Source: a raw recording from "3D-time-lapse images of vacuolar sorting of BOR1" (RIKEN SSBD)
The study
The authors image BOR1, a plasma-membrane borate exporter of Arabidopsis roots, after a rise in boron supply, and ask whether the adaptor complexes AP-3 and AP-4 take part in its trafficking.

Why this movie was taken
It is one of a set comparing wild-type controls with ap3 and ap4 subunit mutants. This living 4-day-old seedling is an ap4b-2 mutant, lacking the beta subunit of AP-4 (original file names say ap4b-1). It expresses BOR1-GFP from the BOR1 promoter with its 5'UTR, which mediates boron-dependent translational repression. It was grown on 0.5 µM boric acid and moved to 100 µM at time 0, before the first frame. Root epidermis, single confocal plane, 23 °C. Left: BOR1-GFP in grey. Right: same field, BOR1-GFP green, membrane and endocytosis dye magenta (inferred to be FM4-64; staining time unknown). Each panel is 160 µm wide. Nine frames: nominally 3, 15, 30, 45, 60, 75, 90, 105 and 120 min; the 75 and 105 min frames are black placeholders. Snapshots were refocused by hand and are not aligned, so single puncta cannot be followed. Laser and gain were constant; contrast is fixed, without bleach correction. Brightness is not comparable between movies.

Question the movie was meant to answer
Where is BOR1-GFP, and does its distribution or amount change, over two hours of high boron without AP-4 beta?

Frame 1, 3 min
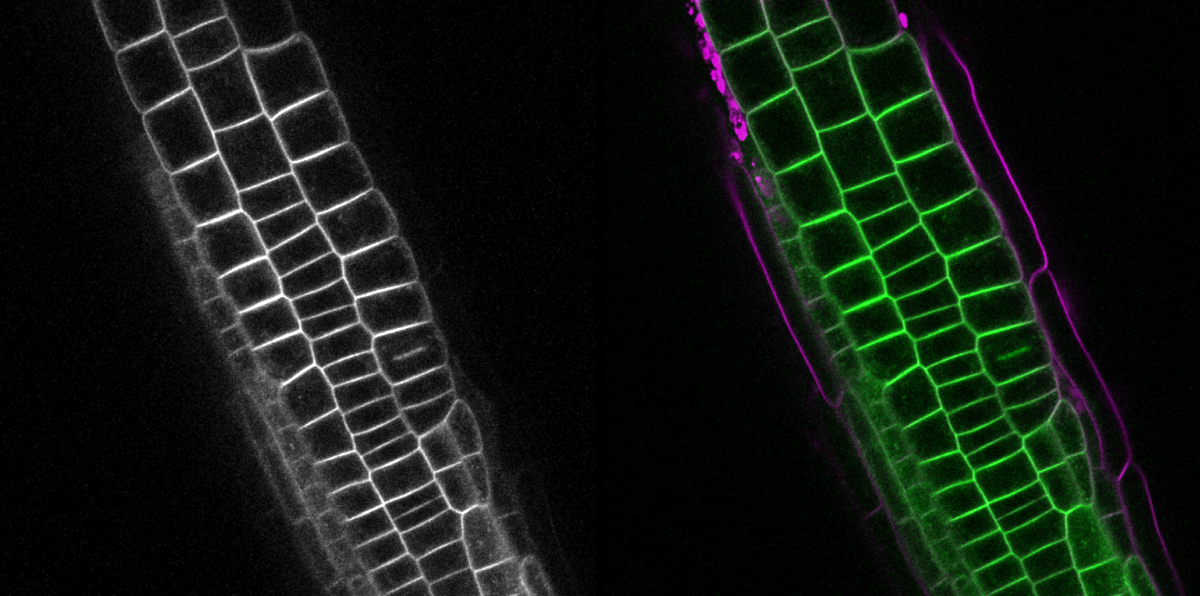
This root's epidermis is still set for boron scarcity: BOR1, the exporter that moves borate out of cells toward the xylem, sits mainly at the plasma membrane. BOR1-GFP sharply outlines the cells, strongest at the transverse boundaries and much weaker on the outward-facing membranes, as expected for a transporter polarised toward the stele [PMC8136889]. Cell interiors are dark with only a few faint puncta, so three minutes of high boron have not visibly cleared it.

The short cells lie toward the tip, in the meristem, and longer ones lie shootward. One epidermal cell is dividing: BOR1-GFP labels a bar across its middle that does not reach the side walls, a growing cell plate, so the transporter is being delivered to new membrane. The dye is brightest on root cap cells and the root surface and also faintly outlines the epidermal cells, but labels few internal bodies, so it is a poor guide to endosomes here.

In earlier work, high boron triggers BOR1 ubiquitination, endocytosis and sorting through multivesicular bodies to the vacuole; the 5'UTR represses new synthesis, but only at higher boron than triggers degradation [PMC8136889]. AP-4 acts at the trans-Golgi network in vacuolar sorting [PMC7997971]. The test is whether BOR1 still leaves the membrane and disappears without AP-4 beta, or lingers in internal compartments.

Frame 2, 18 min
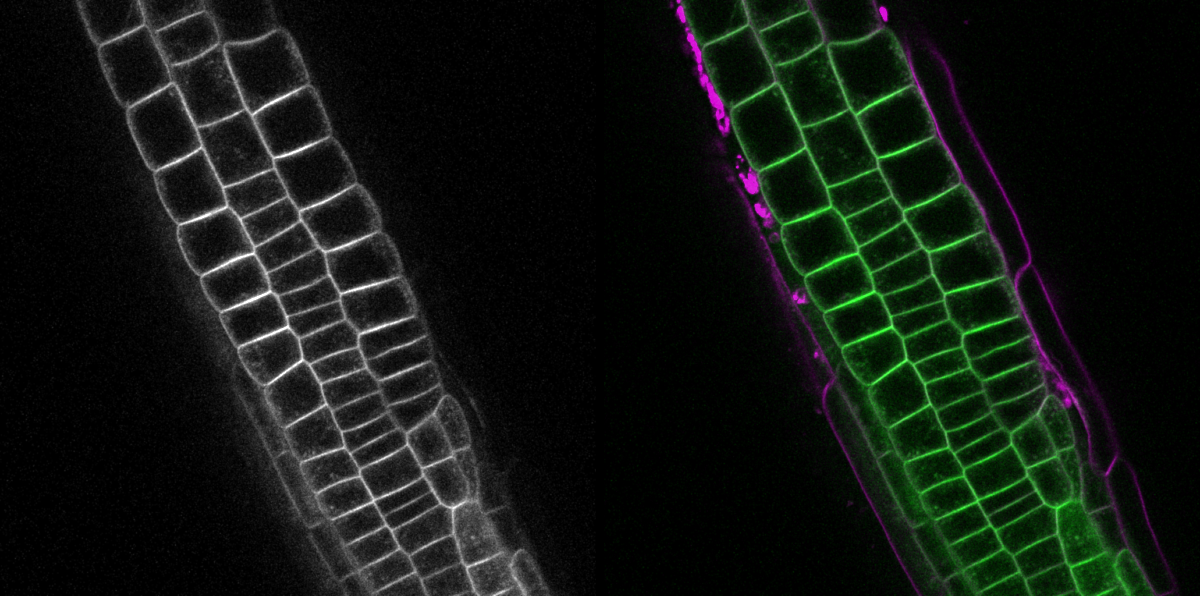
The epidermal cells still hold nearly all their BOR1 at the surface, and any inward movement is only beginning. By this second time point (nominally 15 min), a few more fine BOR1-GFP puncta can be picked out in the central file and the small meristematic cells, but their number across the epidermis has hardly risen. In two wild-type roots of the same series puncta are already clearly more numerous by now, so the mutant's response may be starting slowly, though one root cannot establish that. The puncta could be trans-Golgi network/early endosomes or multivesicular bodies, and the dye cannot separate them.

The plasma membrane dims mainly in the central file, while the strong transverse boundaries of the flanking files barely change. A shift in focal plane explains such a local drop at least as well as endocytosis. Large cell interiors stay dark.

The dividing cell has apparently finished cytokinesis: its BOR1-labelled plate now spans the cell and joins the side walls, separating two daughters.

One file's outer membrane is now plainly outlined, so its earlier weakness there was partly due to focal plane.

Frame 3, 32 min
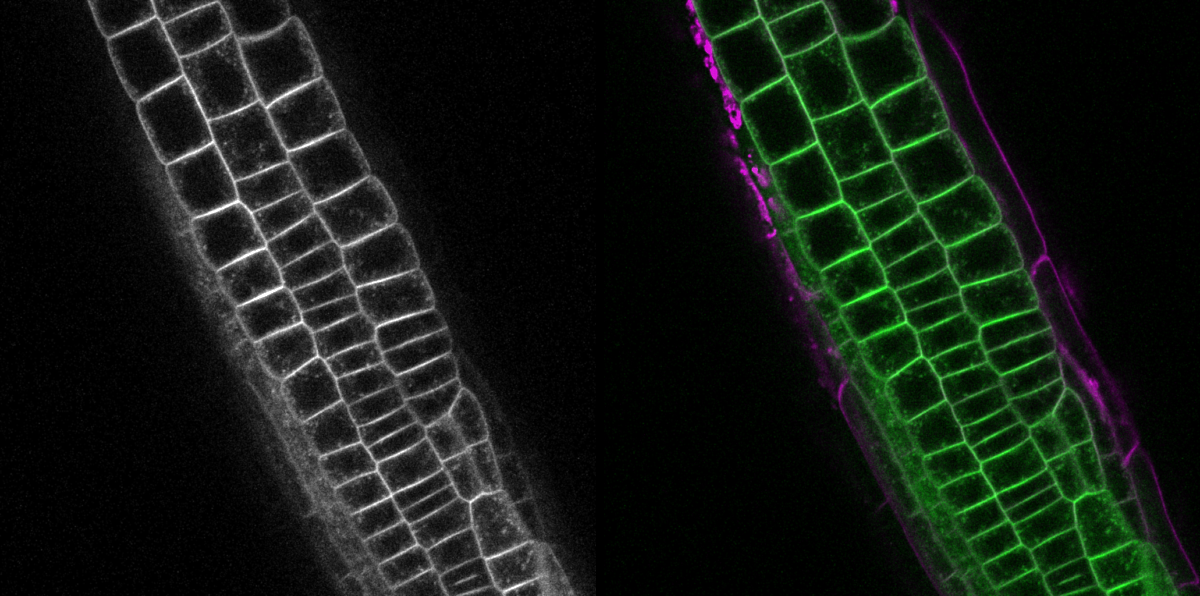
The epidermal cells are now carrying clearly more BOR1 in internal compartments, the first firm sign by this third time point (nominally 30 min) that endocytosis proceeds without AP-4 beta. Puncta are about half as numerous again as at 18 min. They are clearer in the central file and appear in several flanking cells that were nearly clear before, in the cytoplasm around dark interiors that are probably vacuoles in the longer cells and may be nuclei in the short ones. Because bleaching cannot create puncta, the gain points to internalised cargo, though refocusing into cortical cytoplasm could add some.

The plasma membrane still holds most of the BOR1, brightest at transverse boundaries. The central file's transverse walls have brightened slightly since 18 min, so much of their earlier dip was optical, and uptake has so far moved only a modest share. The dark interiors do not rule out vacuolar delivery, since GFP can be degraded or quenched there. The haze along one flank probably comes from the overlying root cap and a changed optical section.

Near the tip, another cell is building a BOR1-labelled cell plate, a short bar not yet reaching the side walls, so membrane delivery continues.

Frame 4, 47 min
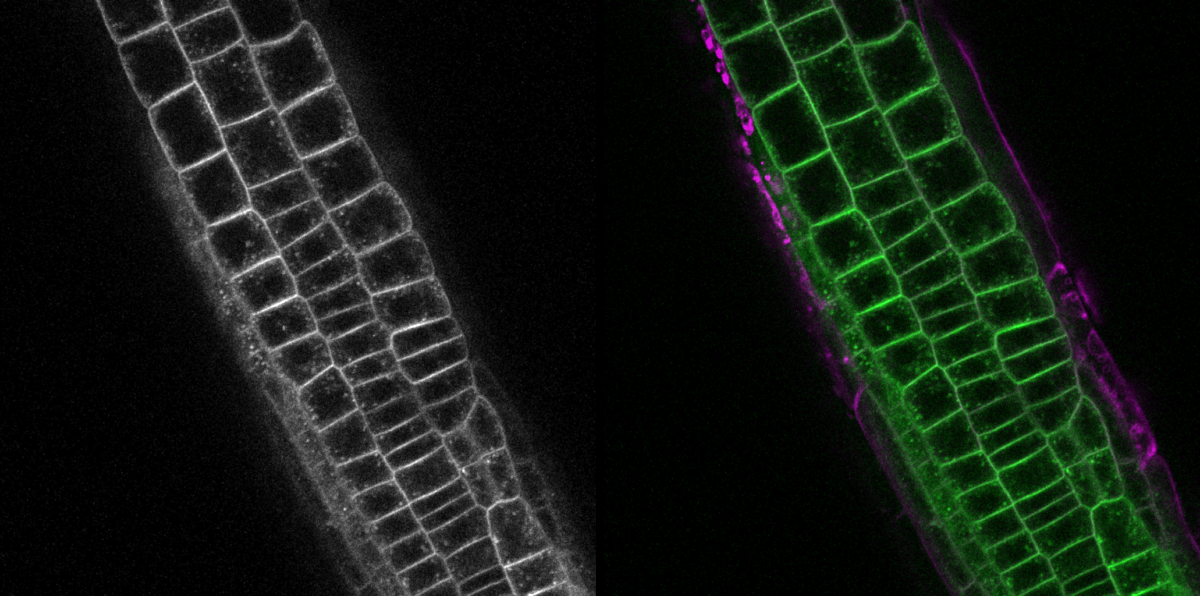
The epidermal cells have moved more BOR1 inside, and the surface pool seems to be shrinking at particular faces. BOR1-GFP puncta are more numerous and distinct in all three files, lying in the peripheral cytoplasm around dark vacuoles or nuclei. Transverse walls have dimmed since 32 min, most in the flanking file that holds the recently divided cell. The dye on walls has weakened by a similar share, so part of this dimming is probably optical or bleaching. Yet the outward-facing membranes have kept their BOR1, which general bleaching would not allow. The pattern suggests that BOR1 is being withdrawn preferentially from the transverse domains it had been concentrated in.

Endocytosis without AP-4 beta is therefore better supported. The larger bodies may be multivesicular bodies filling with cargo, or trans-Golgi network compartments whose exit is slowed; this root alone cannot separate these. Dark interiors still leave vacuolar delivery unresolved.

BOR1 persists at the surface, most strongly at transverse boundaries of the flanking files, so clearance is incomplete and uneven. Near the tip, the cell plate seen at about 32 min now spans its cell, completing a second division.

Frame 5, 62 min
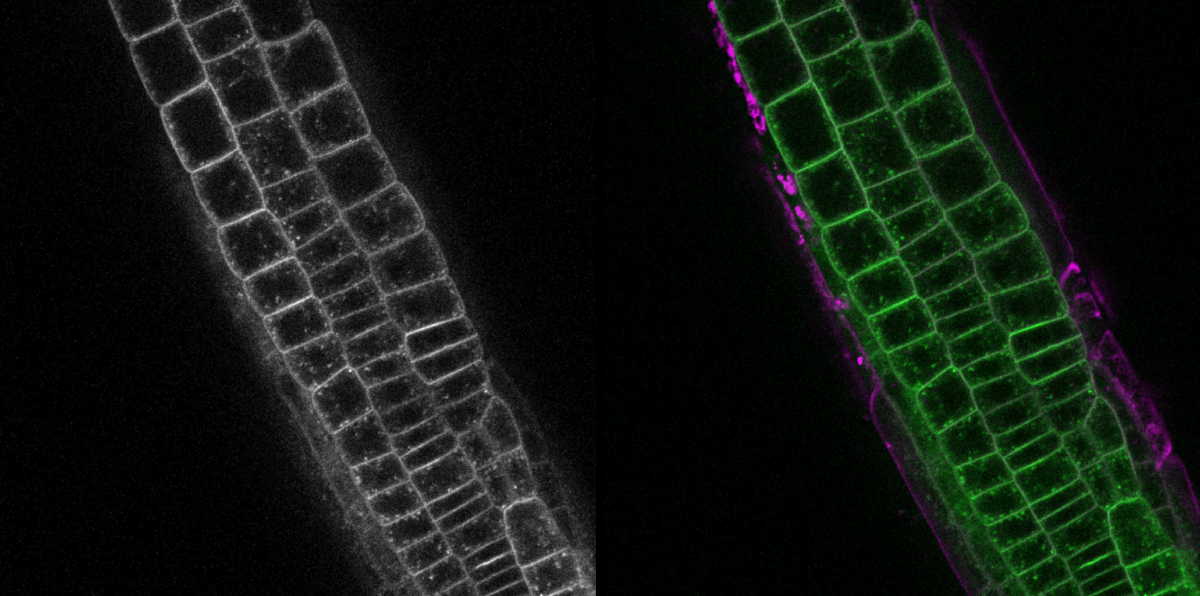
The epidermal cells are now clearly drawing down their surface BOR1. Transverse boundaries have fallen to roughly a third to two-thirds of their 3 min level, and many walls of the central file are almost grey in the overlay because BOR1-GFP has dropped faster than the dye. Most outward-facing membranes have meanwhile kept theirs, so the transverse bias is weakening. This uneven loss beside abundant puncta fits net endocytosis rather than bleaching alone, and shows that AP-4 beta is not essential for BOR1 to leave the membrane.

Puncta stand out against the paler membranes, but their number has levelled off, so entry and exit may now be nearly balanced. They remain small and separate, without large aggregates. In two wild-type roots puncta are already declining by this time, which hints at slower exit here.

Two groups of walls are brighter than their neighbours. One surrounds the daughters of the cell that was dividing at 3 min. The other, near the tip, is a new plate: a bright BOR1-GFP bar crosses a cell that was undivided at 47 min and does not yet reach one side wall. BOR1 is therefore still being delivered to new membrane an hour into high boron, whether newly made or recycled.

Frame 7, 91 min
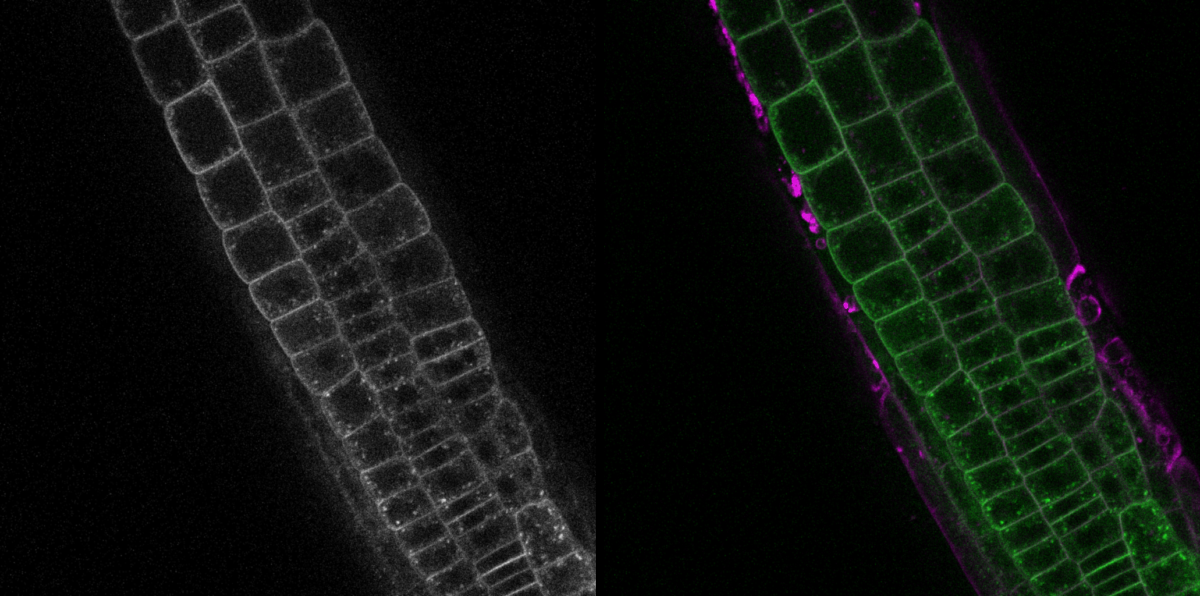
The epidermal cells keep drawing down surface BOR1 while internal puncta decline but persist. The walls around the two daughters of the first division, still bright at 62 min, have lost about half their BOR1-GFP, and small bodies now lie inside those cells. Near the tip, a larger flanking cell has likewise lost much of its bright outline and gained puncta. BOR1-GFP on the walls falls faster than the dye, so these paired changes support continued endocytosis without AP-4 beta, although bleaching and refocusing probably contribute.

Across the epidermis puncta retain about two-thirds of their peak signal, whereas in two wild-type roots about a tenth is left by now. Cargo therefore probably leaves endosomes more slowly without AP-4 beta. Puncta remain commonest in the short meristematic cells, while several longer shootward cells show fewer than before. No large aggregates suggest a complete block.

Some membrane BOR1 remains, including around one shootward cell, whose outward face is now nearly as bright as its transverse walls. Near the tip, the plate that was growing at 62 min now spans its cell and is among the brightest walls, beside an older wall that has faded.

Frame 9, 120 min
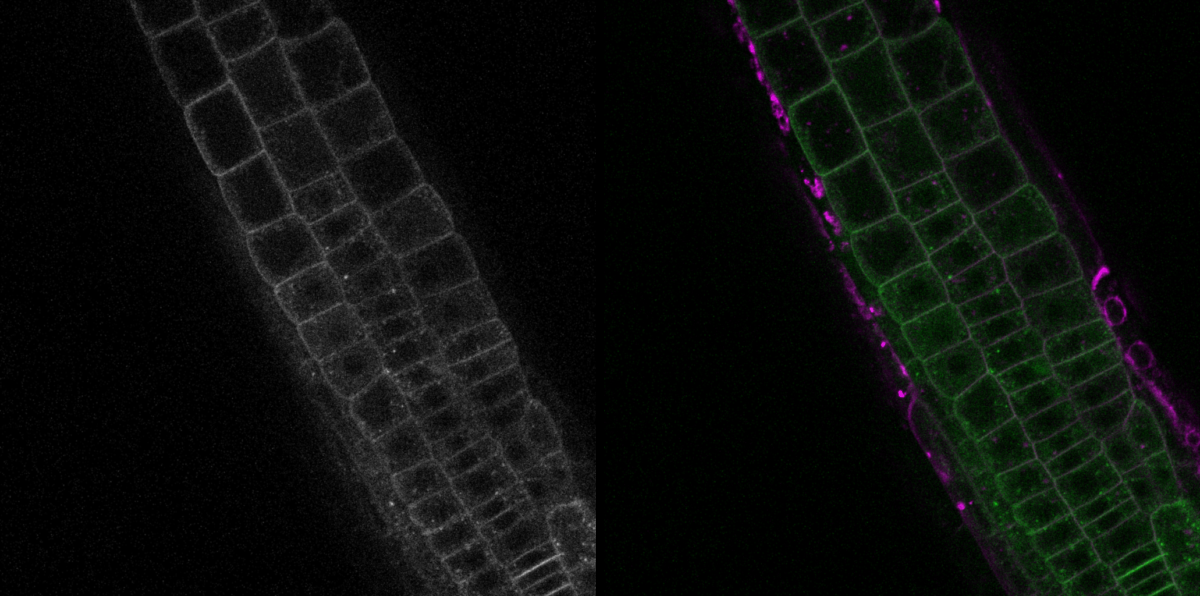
The epidermal cells are now losing BOR1 from internal compartments as well as from the surface. BOR1-GFP outlines have faded further in all three files, most to roughly a fifth of their 3 min level, and puncta are fewer and mostly fainter, even in the short cells that held many at 91 min. A fall in both pools fits cargo leaving endosomes for degradation faster than uptake replaces it, so exit is not fully blocked without AP-4 beta. Bleaching or a hazier section could also dim both.

Exit does look slow. Puncta here keep about a third of their peak signal, as in two AP-4 mu mutant roots, while in two wild-type roots almost none remain. That fits a role for AP-4 in moving BOR1 onward from endosomes, though few roots are compared.

The brightest transverse walls near the tip are the two plates built during high boron, at about 32 and 62 min; the older wall between them is less than half as bright, with no comparable deficit in dye. Young walls thus keep BOR1 that older ones have lost.

Dye-labelled bodies are now clearer inside several longer cells, most with little BOR1-GFP. They show that dye has entered, and may be late compartments where cargo is sparse or GFP is lost, but vacuolar arrival itself is not shown.

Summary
In boron-poor roots, BOR1 at the plasma membrane exports borate toward the xylem. In earlier work, high boron triggers its ubiquitination, endocytosis and vacuolar degradation; 5'UTR repression of synthesis needs higher boron than degradation does [PMC8136889]. At 3 min, BOR1-GFP in this ap4b-2 epidermis lay mainly at the plasma membrane, strongest at transverse boundaries, with few puncta. Puncta hardly increased by 18 min, rose clearly by 32 min and levelled off at 47 to 62 min. Transverse membranes dimmed from 47 min, while most outward-facing ones held their signal until about 62 min. By 120 min membranes were at roughly a fifth of their starting signal and puncta at about a third of their peak. The likely process is endocytosis into endosomes followed by slow onward clearance. Meanwhile cytokinesis continued: cell plates growing at 3, 32 and 62 min were all labelled by BOR1-GFP and all joined the side walls by the next image.

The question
Largely answered for location, partly for amount. BOR1-GFP starts at the plasma membrane (3 min), appears in puncta (32 and 47 min), and falls in both places by 91 to 120 min, so AP-4 beta is not essential for BOR1 to leave the membrane. Clearance is probably slowed: at 120 min puncta keep about a third of their peak signal, as in two AP-4 mu mutant roots (a third to nearly a half), against about 1% in two wild-type roots. Membrane signal also falls less, to 23% here against 13 to 15% in wild type. Limits are one root per movie, brightness that is not comparable between movies, saturated transverse walls at 3 min, uncorrected bleaching and refocusing, and two missing time points. The movie shows neither vacuolar arrival nor the identity of the puncta.

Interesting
1. The transverse walls near the tip that stay bright at 120 min are new cell plates. One was absent at 47 min and growing at 62 min; at 120 min it is about three times as bright as the older wall beside it. BOR1 is thus delivered to new membrane well into high boron. Whether it is newly made, recycled or retrieved slowly is a guess. Photoconvertible BOR1 with a cell-plate marker would separate old from new protein.

2. The transverse bias weakens. Outward faces of two shootward cells carried about 20 to 40% of the transverse signal at 3 min, 60 to 80% at 62 min and nearly equal signal at 91 min. BOR1 may be removed faster from transverse domains, or spread laterally. Confidence is moderate: bleaching would dim both alike, but focus matters, and wild type was not measured for this. Z-stacks with domain-specific measurements and a non-responsive membrane protein would test it.

3. Dye-labelled bodies inside longer cells at 120 min contain little BOR1-GFP; only about a tenth lie on a BOR1 punctum. They may be late compartments where GFP is lost, or a route BOR1 does not take. Confidence is low. Timed dye pulses, endosome and vacuole markers, and concanamycin A or dark incubation to preserve vacuolar GFP would distinguish these.

